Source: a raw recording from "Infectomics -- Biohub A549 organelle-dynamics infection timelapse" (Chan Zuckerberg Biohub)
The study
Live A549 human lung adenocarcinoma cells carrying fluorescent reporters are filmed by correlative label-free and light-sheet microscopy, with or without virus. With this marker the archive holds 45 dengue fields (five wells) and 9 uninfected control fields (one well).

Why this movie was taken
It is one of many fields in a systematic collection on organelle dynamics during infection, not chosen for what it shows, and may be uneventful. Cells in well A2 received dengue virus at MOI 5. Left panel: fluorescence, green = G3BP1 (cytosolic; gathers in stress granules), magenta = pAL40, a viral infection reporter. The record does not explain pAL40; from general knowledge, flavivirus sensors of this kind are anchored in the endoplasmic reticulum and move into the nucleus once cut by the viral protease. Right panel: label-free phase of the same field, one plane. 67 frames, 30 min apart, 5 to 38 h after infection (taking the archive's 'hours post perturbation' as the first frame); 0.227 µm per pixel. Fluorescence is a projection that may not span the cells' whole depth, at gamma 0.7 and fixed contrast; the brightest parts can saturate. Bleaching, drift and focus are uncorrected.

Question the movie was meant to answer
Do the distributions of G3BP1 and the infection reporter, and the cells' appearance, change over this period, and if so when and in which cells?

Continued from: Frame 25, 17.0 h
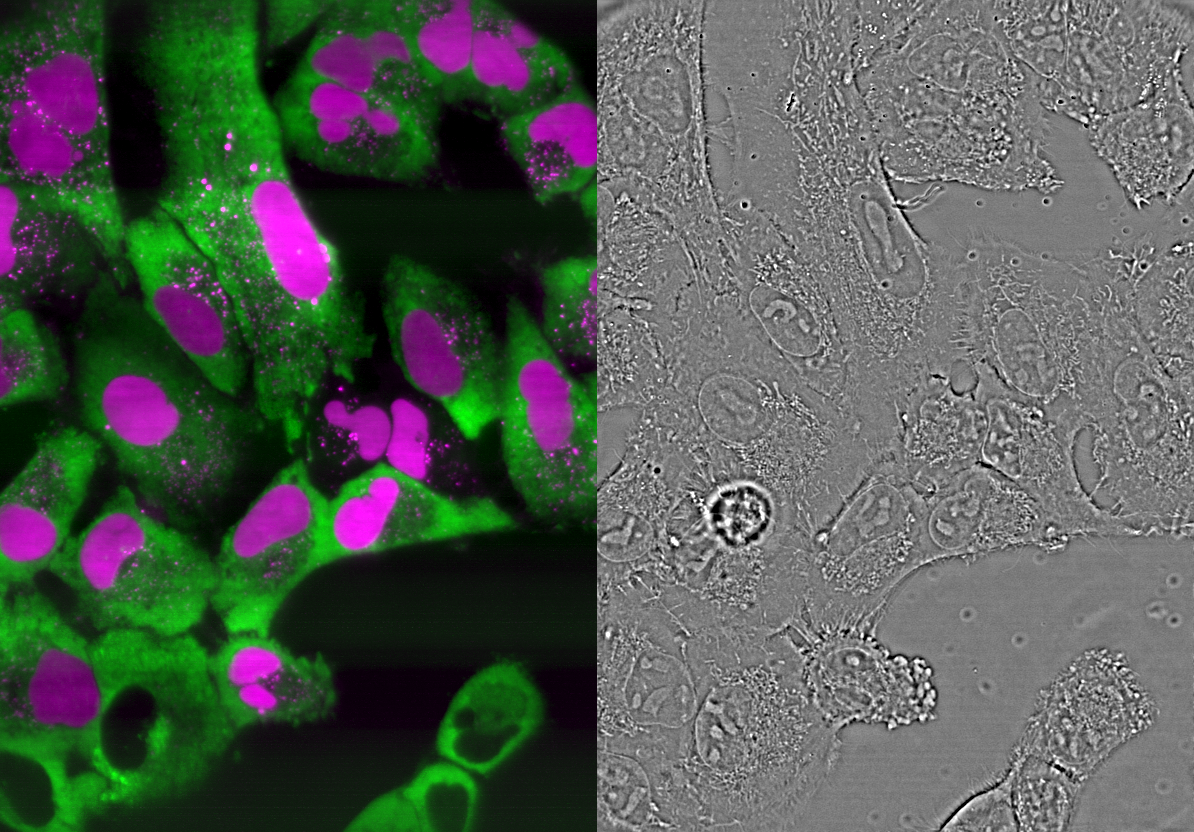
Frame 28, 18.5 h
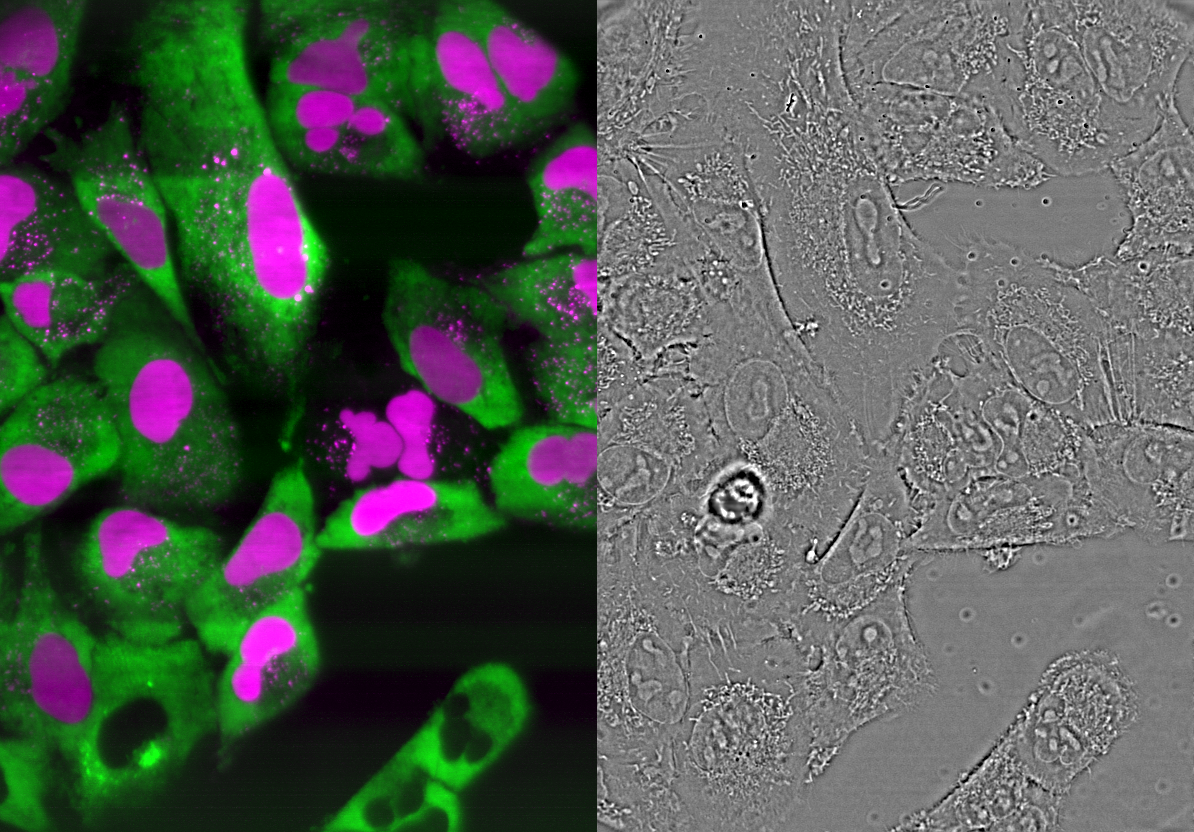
Reporter release has largely levelled off in the brightest cells, and most of the change now is in cell shape. The elongated cell's nuclear pAL40 holds near its maximum, the large left cell's still rises slightly, and the left-hand former granule cell keeps a dim nucleus as it narrows and migrates. Cells therefore remain unequal, probably in how far infection has progressed, although reporter expression also differs. The cell along the free edge below the recent daughters brightens as it elongates, so compaction may add to any further release.

The cell with the two-lobed nucleus respreads by 17.5 h, protrudes a bleb at 18 h and stretches out again, so its contraction was not early death. The elongated upper cell withdraws its lower end, leaving thin strands.

In the pAL40-poor lower-left cell, the G3BP1 patch persists and condenses into a bright clump beside the nucleus, which thick cytoplasm explains less well. A local aggregate or fused granules are possible; elsewhere G3BP1 stays smooth.

Both lower-right daughters have lobed nuclei. Their mother's nucleus was already deeply notched before it divided, and lobed nuclei are common in the uninfected fields, so this is probably A549 background rather than a failed division.

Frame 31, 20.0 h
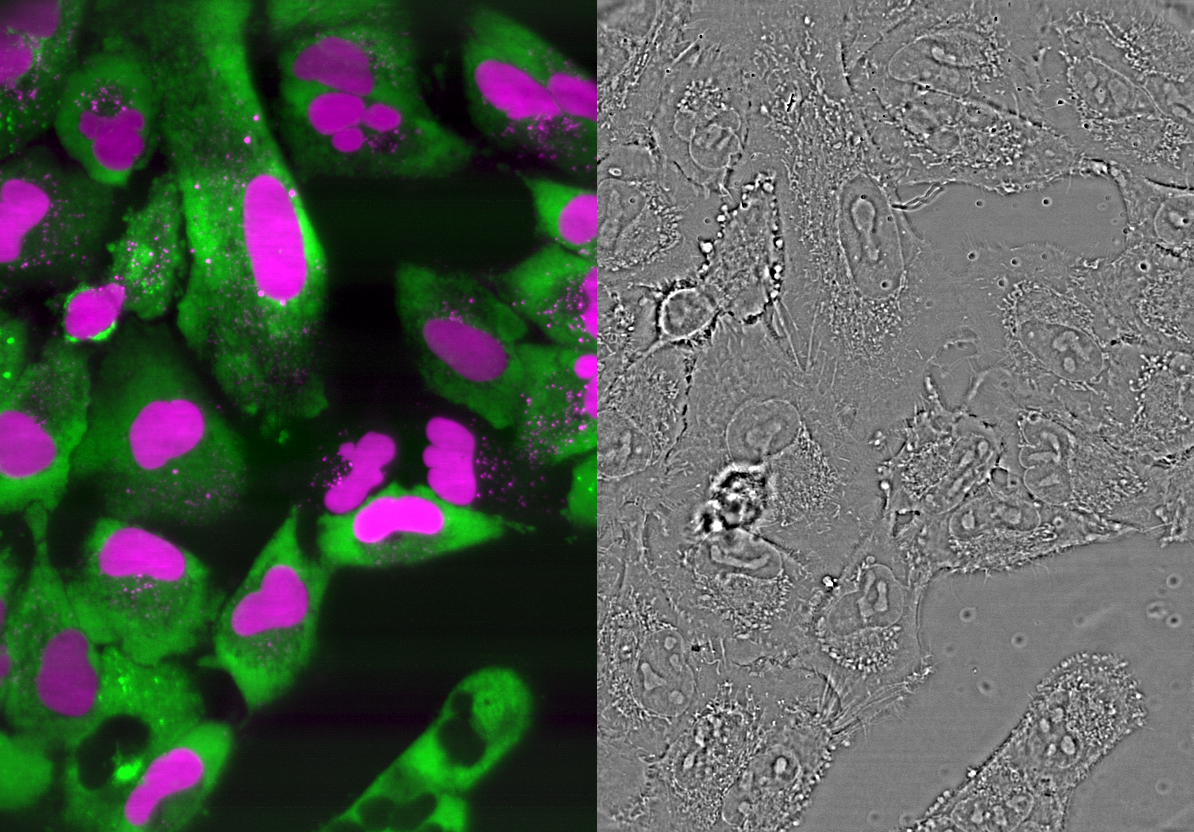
G3BP1 may be starting to condense again, this time in pAL40-poor or partly visible cells. By 20 h, small foci dot the cytoplasm of the pAL40-poor lower-left cell, while the clump beside its dark nucleus shrinks but persists. A few bright foci also appear from 19.5 h in a cell at the left edge. New stress granules are plausible, but the foci are sparse and most cells stay smooth.

The left-hand former granule cell pulls in its lower process and retreats upward, becoming compact. Its nucleus folds and looks somewhat brighter, which compaction could explain without release. A small neighbour moves into the vacated gap behind a flattened, bead-edged lobe, while its body and nucleus contract. This could be strained migration or early injury; its nucleus remains intact.

Nuclear pAL40 is otherwise nearly steady. The G3BP1-poor daughters move apart with both nuclei deeply lobed, and the cell with the two-lobed nucleus crawls away from its neighbour. The dead cell's remains become irregular, still without proof of engulfment.

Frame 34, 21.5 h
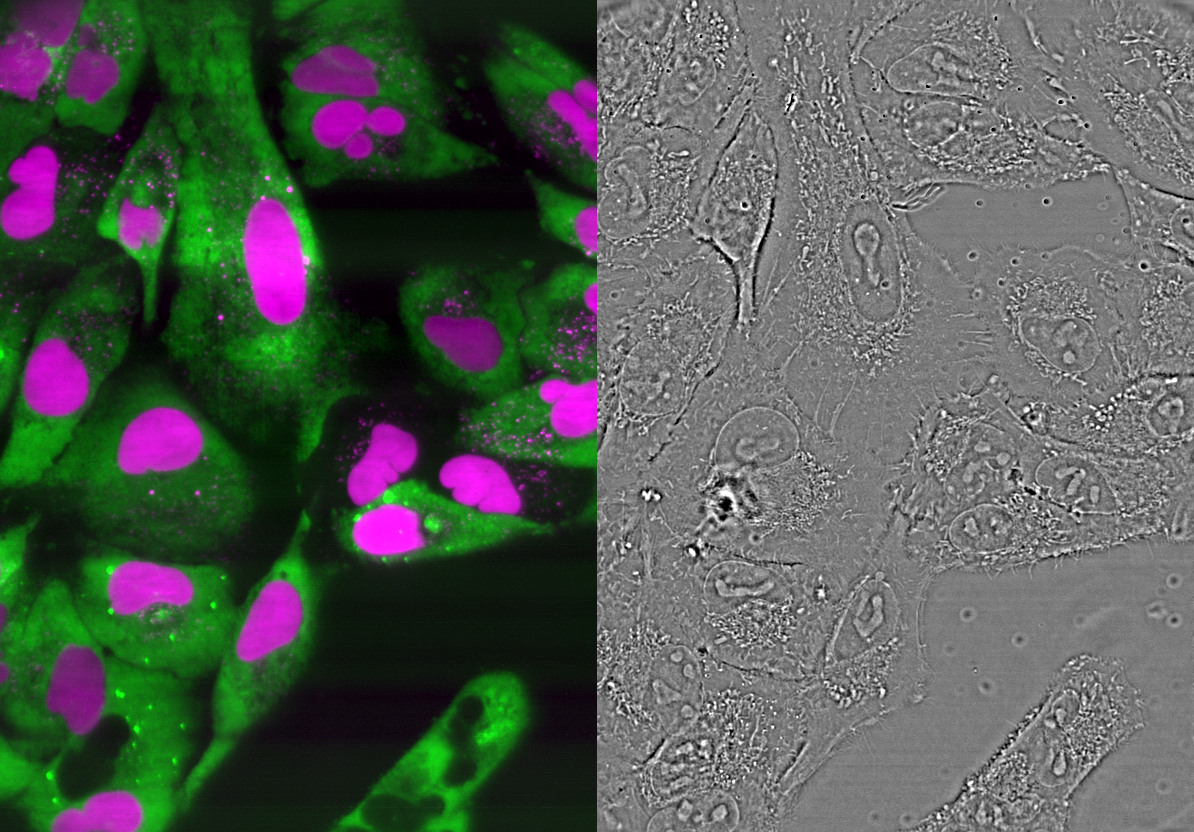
Stress granules are now forming in cells with bright pAL40 nuclei, so the two readouts coincide clearly for the first time. By 20.5 h the cell just below the dead remains has filled with small G3BP1 foci; by 21 h only a few remain, mostly toward its edge. The free-edge cell, whose nucleus is among the brightest, follows at 21 h with larger foci that partly persist at 21.5 h. Stalled translation triggered by viral RNA is plausible: in dengue-infected A549 cells PKR-dependent eIF2α phosphorylation rises after 12 h and peaks at 24 h [PMC10653888]. The quick turnover suggests that infected cells can still assemble granules but do not sustain them. The pAL40-poor lower-left cell keeps discrete foci while the clump by its dark nucleus disappears, strengthening the case for stress granules there.

The small neighbour was not dying: it smooths its blebs by 21 h and extends a thin process by 21.5 h. Its nucleus dims as it respreads, suggesting compaction had boosted its pAL40 signal. The dead cell's remains look smaller beside the large left cell's nucleus, without showing whether they are being cleared.

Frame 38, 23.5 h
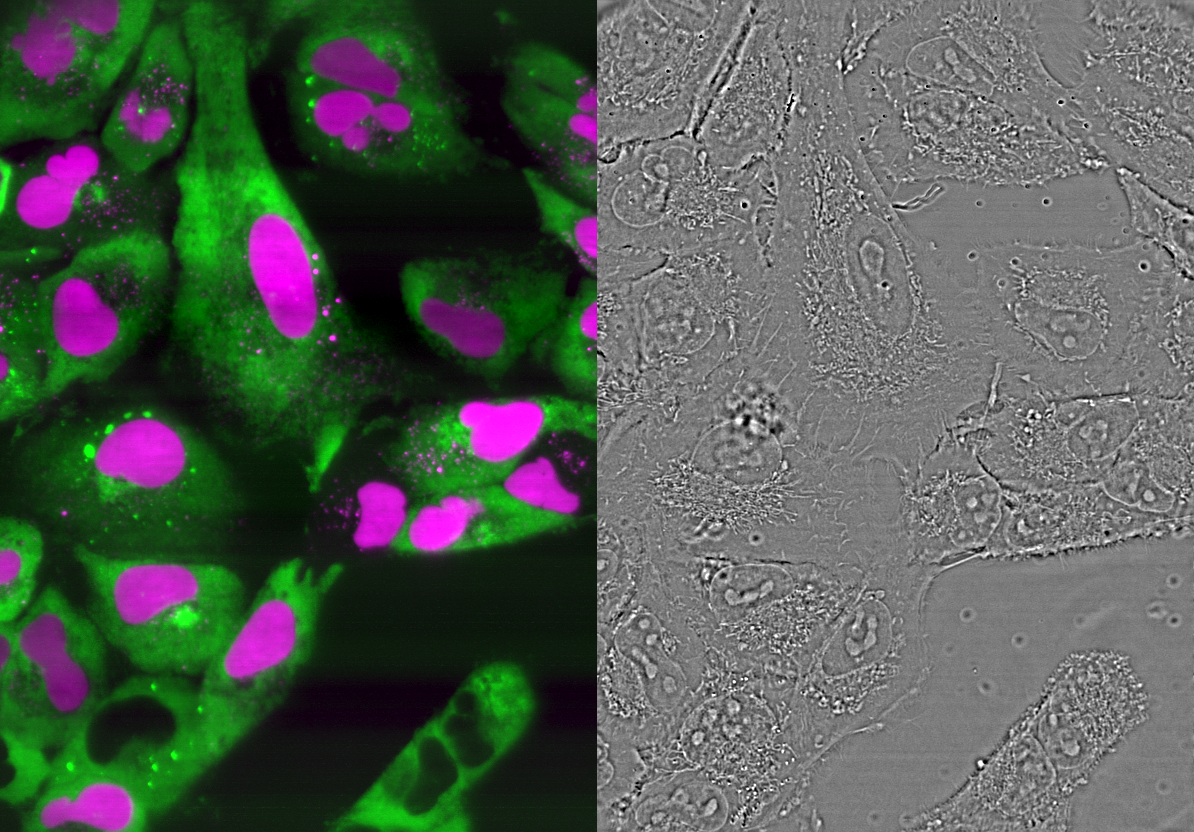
Stress granules keep spreading through reporter-positive cells, one cell at a time. The large left cell beside the dead remains, with a bright pAL40 nucleus, is smooth at 22 h and full of scattered G3BP1 foci by 22.5 h; by 23.5 h it has fewer, larger foci near the nucleus, as fusing condensates would. The upper cells around the multilobed nucleus gain foci from about 22.5 h. This asynchrony favours cell-intrinsic triggers, plausibly viral RNA acting through PKR, over a field-wide shock. Small foci could also be RNase L-dependent bodies, which contain G3BP1 but are not stress granules [PMC7008361]. The free-edge cell loses most foci while its nucleus folds, so granules turn over without clearing its nuclear reporter. In the cell below the remains, G3BP1 instead gathers into a persistent clump beside the nucleus, possibly merged granules.

A bright nucleus alone does not predict granules: the elongated upper cell stays smooth.

The dead cell's remains persist: from 22.5 h a vesicular cluster lies over the large left cell's nucleus, either engulfed or resting on top.

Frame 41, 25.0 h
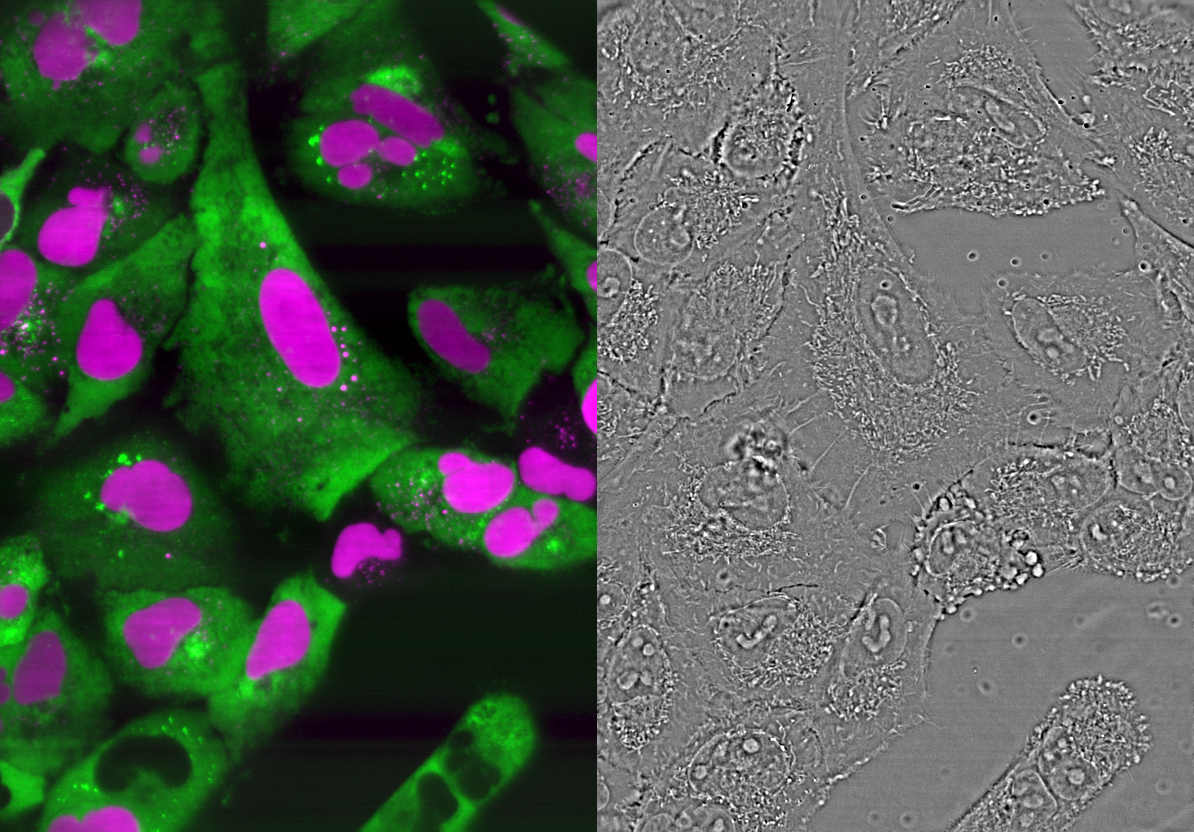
Stress granules are now being maintained and enlarged in some cells rather than appearing in many new ones. In the upper cells around the multilobed nuclei, G3BP1 foci are few and small at 24 h but numerous and bright by 25 h, so assembly is outpacing turnover there. The large left cell under the dead remains gathers its foci into clusters beside an increasingly notched nucleus, consistent with transport and merging. The pAL40-poor lower-left cell trades larger foci for smaller ones near its edge. Persistent translational arrest is plausible, although PKR activity is not measured.

The elongated upper cell remains the clear exception: with strong nuclear pAL40 and smooth G3BP1, it spreads a broadening lower lamella without visible stress; most of its apparent advance at 25 h is a shift of the whole field. This could reflect viral suppression of granules or simply a weaker trigger.

At the left end of the central cluster, a G3BP1-poor cell contracts abruptly and blebs by 25 h. Its nucleus bends but stays bright and unfragmented, so this could be retraction or early death; earlier blebbing often reversed. A small upper-left cell also contracts, without obvious nuclear breakup.

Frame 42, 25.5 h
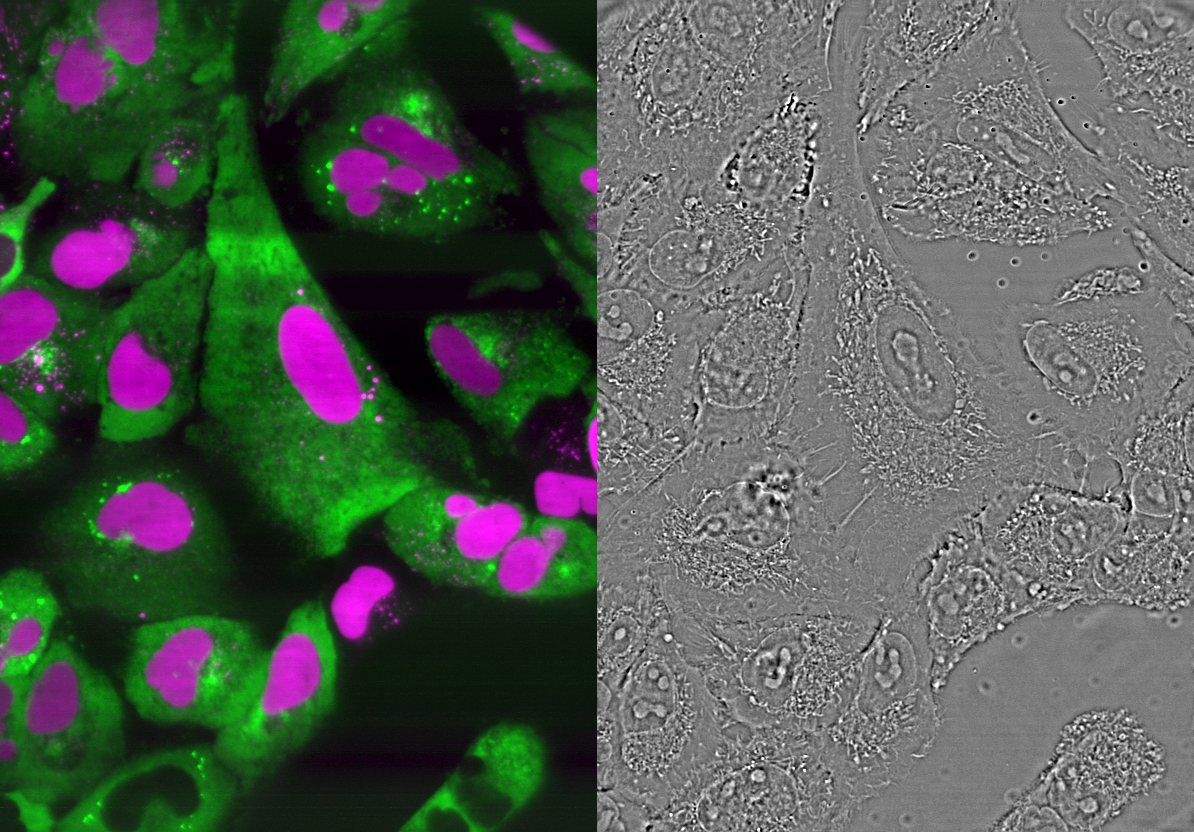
The cluster's G3BP1-poor cell was not dying at 25 h. By 25.5 h it has shed most of its blebs and respread along the free edge, and its nucleus has smoothed and still holds bright pAL40. An intact envelope and recovered adhesion point to a reversible actomyosin contraction, as in several cells before. The small upper-left cell remains contracted with a ragged margin, so its fate is open.

Stress granules persist without a new wave. The upper multinucleate cell keeps many foci around its nuclei, while those beside the remains-bearing cell's nucleus draw into an elongated clump, as merging condensates would. The cell to the right of the elongated one, which is the right-hand granule former of 11 to 13.5 h, gains a brighter perinuclear G3BP1 patch and fine peripheral foci, still with only modest nuclear pAL40. This looks like a second round of assembly in the same cell, consistent with cycling granules, but thicker cytoplasm could explain the patch.

The elongated cell stays smooth despite strong nuclear pAL40, so reporter release still does not predict granules. Nuclear reporter is otherwise steady.

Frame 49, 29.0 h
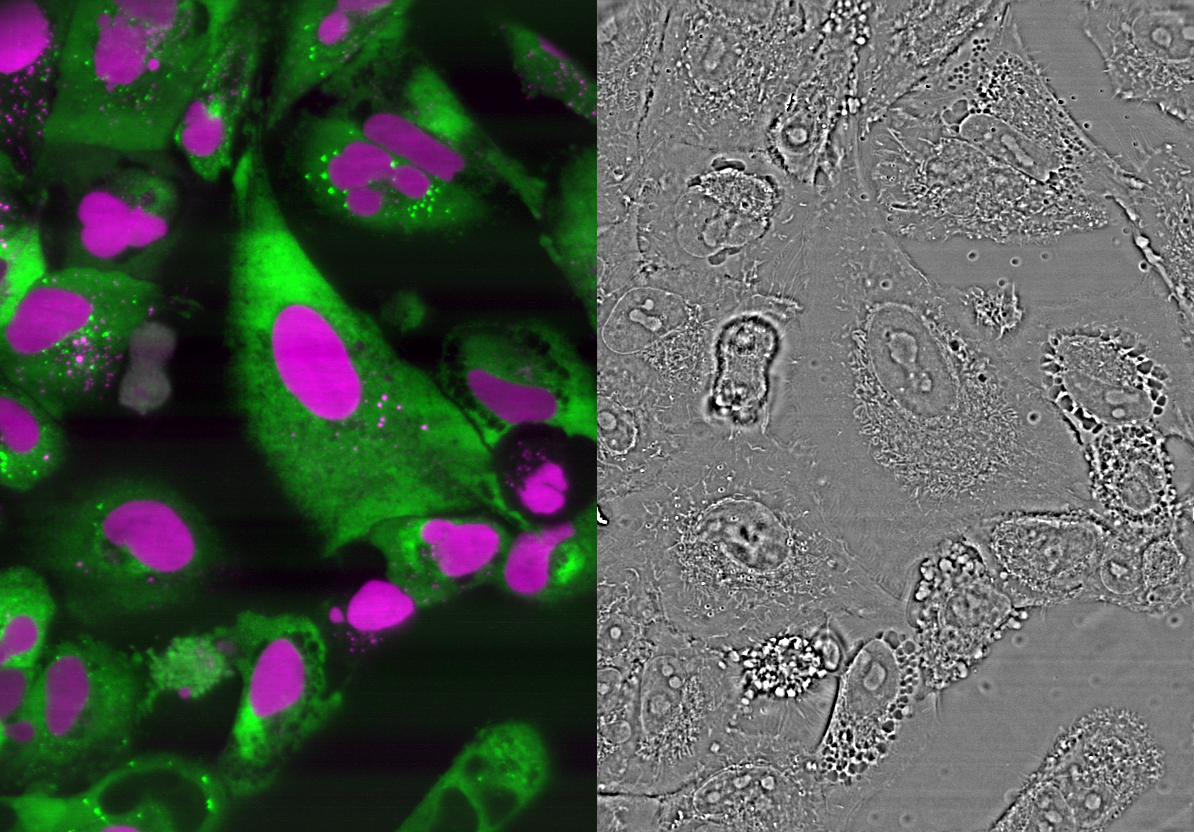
Large vacuoles now appear in several cells, a new sign that membranes or fluid balance are disturbed. They first riddle a cell at the upper edge at 26 h, and largely recede there by 28 h. They then spread through a narrow cell at the gap's edge by 28 h and the cell right of the elongated one by 29 h, excluding G3BP1. Dengue-related ER or endosomal swelling is plausible; nothing comparable appears in the uninfected fields, which argues against imaging stress alone. Beside the second, a G3BP1-poor cell has vacuolated and its nucleus shrinks irregularly, probably injury.

The gap-edge cell's left neighbour, the first bright-nucleus cell to form granules at 20.5 h, collapses abruptly between 28 and 28.5 h into a blebbed mass and its nuclear pAL40 is lost by 29 h, resembling apoptosis.

Division continues despite bright nuclear reporter: the cell left of the elongated one mixes pAL40 through its cytoplasm at 28.5 h and forms a cleavage furrow by 29 h.

Granules fade in the remains-bearing cell but persist in the upper multinucleate cell. One pAL40-poor lower-right cell carries foci from about 26.5 h that mostly fade by 28.5 h. The elongated cell stays smooth. The small upper-left cell respreads, so its contraction was reversible.

